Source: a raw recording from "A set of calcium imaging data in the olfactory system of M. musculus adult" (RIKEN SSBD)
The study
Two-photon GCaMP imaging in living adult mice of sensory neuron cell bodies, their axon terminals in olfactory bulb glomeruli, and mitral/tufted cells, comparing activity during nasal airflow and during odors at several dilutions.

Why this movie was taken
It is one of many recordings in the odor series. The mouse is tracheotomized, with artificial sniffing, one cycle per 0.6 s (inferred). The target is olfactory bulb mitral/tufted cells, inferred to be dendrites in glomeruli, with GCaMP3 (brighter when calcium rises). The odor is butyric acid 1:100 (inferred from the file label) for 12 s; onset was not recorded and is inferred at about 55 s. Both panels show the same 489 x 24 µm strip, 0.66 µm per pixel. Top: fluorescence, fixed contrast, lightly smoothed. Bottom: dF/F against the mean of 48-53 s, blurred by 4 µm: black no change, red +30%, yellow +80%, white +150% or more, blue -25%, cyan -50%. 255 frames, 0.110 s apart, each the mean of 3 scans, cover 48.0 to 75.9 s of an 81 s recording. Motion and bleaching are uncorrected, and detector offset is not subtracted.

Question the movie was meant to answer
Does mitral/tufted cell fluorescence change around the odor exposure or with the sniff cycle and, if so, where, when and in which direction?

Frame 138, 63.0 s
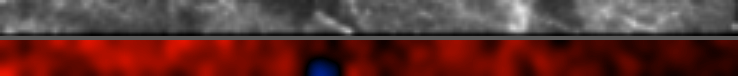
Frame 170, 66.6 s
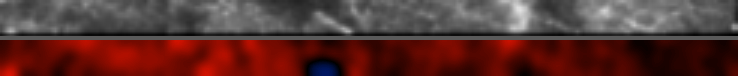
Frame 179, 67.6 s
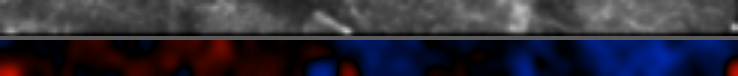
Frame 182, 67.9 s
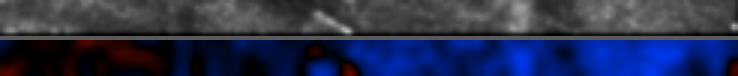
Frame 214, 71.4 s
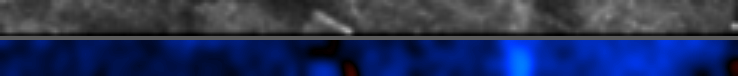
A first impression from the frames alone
Odor-offset drop is nearly the same size everywhere, whatever the remaining plateau. From the sniff-averaged values in the notes, early tufts go from about +2% to about -20% and far tufts from about +10-14% to about -10%. Both steps are roughly 20-24 points, despite very different levels just before. Inference: late odor drive may be similar in these glomeruli, and the visible plateau differences may reflect a slow negative offset that built up during the odor by different amounts. The early tufts would then not be adapted to zero; their 'baseline' level would be odor drive balanced against suppressed resting drive. A common brightness step from a focus change makes the same prediction, so this matters for both biology and artifact.

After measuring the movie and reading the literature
Equal odor-off drop, unequal loss of resting signal
When a 12-second odor ends, four neighbouring mouse olfactory bulb regions lose a similar fraction of their brightness although they looked differently active just before, and the regions that looked least active are the ones that end up darkest, but whether this means equal odor drive is untested.

What cannot be tested comes first: there are no shorter pulses, no static marker and no input recording, so equal odor drive is not shown. The one available optical test, subtracting the dark gap between regions, went partly against it.

At the end of butyric acid, fluorescence in this strip of presumed mitral/tufted dendrites falls well below its pre-odor level. The reader saw a fall of equal size whatever the plateau. In this movie four regions fall by 21, 23, 26 and 25 dF/F points from plateaus of +11, +14, +11 and +4. The pattern recurs in 4 of 4 movies of the same strip, tightly in 2 and loosely in FOV2_4. It is not true everywhere: in 4 of 4 the oblique process drops 12, the edge 16-18 and the profile 32-42.

A common focus change is unlikely. Early tufts fall 0.12-0.29 s before far tufts in 4 of 4, sniff modulation shrinks far more than a dimming would allow, and the oblique process keeps 85-97% of its fine contrast, although pattern correlation does decline and it shifts slightly.

The inference of a negative offset during the odor has partial support. Regions following the sniff cycle more strongly before odor sink deeper afterwards in 4 of 4 movies (r -0.69 to -0.90), also within regions (-0.64 to -0.68), whereas the step is unrelated. The post-odor pattern from other trials predicts the pattern during odor with reversed sign at onset and a slope of 0.73-1.22 at 59.3 s, though it later dips to 0.10 once and 0.48-0.61 in three trials at 63 s. So the offset appears early, not gradually over 12 s. Sniff modulation of early and far tufts, unequal at rest, is similar late in the odor.

Several results oppose a clean account. After gap subtraction mid and early steps agree in only 2 of 4, and they have equal resting sniff amplitude yet different undershoots in 4 of 4. Early tufts nearly lose their sniff rhythm after odor, but far tufts keep 32-67%. The slope is near 1 between four regions but 0.23-0.86 within them. Trial-to-trial plateau changes barely predict the post level (slope 0.16). Full offset subtraction opens far-early differences of up to a third. Blur and diffuse light could make steps look alike.

Suppression through loss of ongoing excitation (PMC8059884), mitral adaptation (PMC5719977) and uneven airflow-driven basal activity (PMC13116878) are in print. What remains is the regional comparison of resting sniff tone, plateau and offset step, in about four regions of one strip. The likely source paper (Iwata et al. 2017, inferred) could not be opened.

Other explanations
1) Shared diffuse/out-of-focus signal produces the uniform fractional step: about 50% as a substantial contributor, can coexist. For: gap steps by the same fraction; gap subtraction breaks equality in 2 of 4 and the tone-undershoot match between mid and early in 4 of 4. Against: it cannot by itself make the undershoot differ between regions.
2) Early regions simply adapt more and are separately suppressed after odor, no additive offset during odor: about 35%. For: peak and step correlate (r 0.44-0.73), within-region slope below 1. Against: slope near 1 between regions and equalised late sniff amplitude.
3) Common focus or brightness step: about 5%. Against: sniff amplitude falls to 0.34-0.48 of rest overall, not 0.8-0.9; early half-falls 0.12-0.29 s before far in 4 of 4 (1-3 frames); oblique process drops only 12 points with fine-structure gain 0.85-0.97. For: whole-strip pattern correlation is lower after odor (0.86-0.91) than in the plateau (0.92-0.96), and the oblique process shifts locally by 0.1-0.7 µm, so a small contribution is not excluded.
4) Bleaching: under 3%; the step is abrupt and the pre-odor baseline moves 0-3 points (up to 7 in profile).

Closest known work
Nearest: PMC8059884 (opened by passages): overt M/T suppression often comes with glutamate below baseline, read as loss of ongoing excitatory drive. Same kind of suppression; left as new: comparing offset step, plateau and resting sniff amplitude by region.
PMC5719977 (opened by passages): mitral cells adapt to about 50% of peak by 15 s, then stable to 40 s; passages read do not relate offset to resting tone.
PMC13116878 (opened by passages): stable, uneven basal glomerular activity partly driven by airflow; awake, no post-odor floor in passages read.
PMC8474650 (opened): output adapts more than input over repeated odors; no match for undershoot.
PMC4672005 (passages): adaptation quickly lowers encoded concentration to a steady state; spikes.
PMC7378796 (passages): sniff-locking; cites Iwata 2017.
PMC4585128 (passages): title attributes habituation to reduced peripheral input; passages read give only pulse design.
PMC6397952 (abstract only): OFF-like responses to concentration decrements.

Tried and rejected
Focus step, motion, bleaching tested and disfavoured. Shared window noise removed by split trials, r(P,Q) 0.76-0.82. Dropped: 'near-silent floor' for all regions (far keeps 32-67% of resting sniff amplitude); trial-varying offset (slope 0.16); detector offset having no effect (it opens far-early gaps of up to a third). Gap subtraction went partly against the claim. Saturation is 0.07-0.08% of top-panel pixels; no consecutive identical frames in the main movie. Not available: pulse series, static fluorophore.
PROCESSING: values come from 8-bit display colours (decoded), 3-scan means, 4 µm blur and an uncorrected offset. Blur and out-of-focus light could make steps more alike; the offset compresses dim regions; the 48.0-75.9 s excerpt hides full recovery. None of these creates the abrupt drop or the regional undershoot by itself (inference).

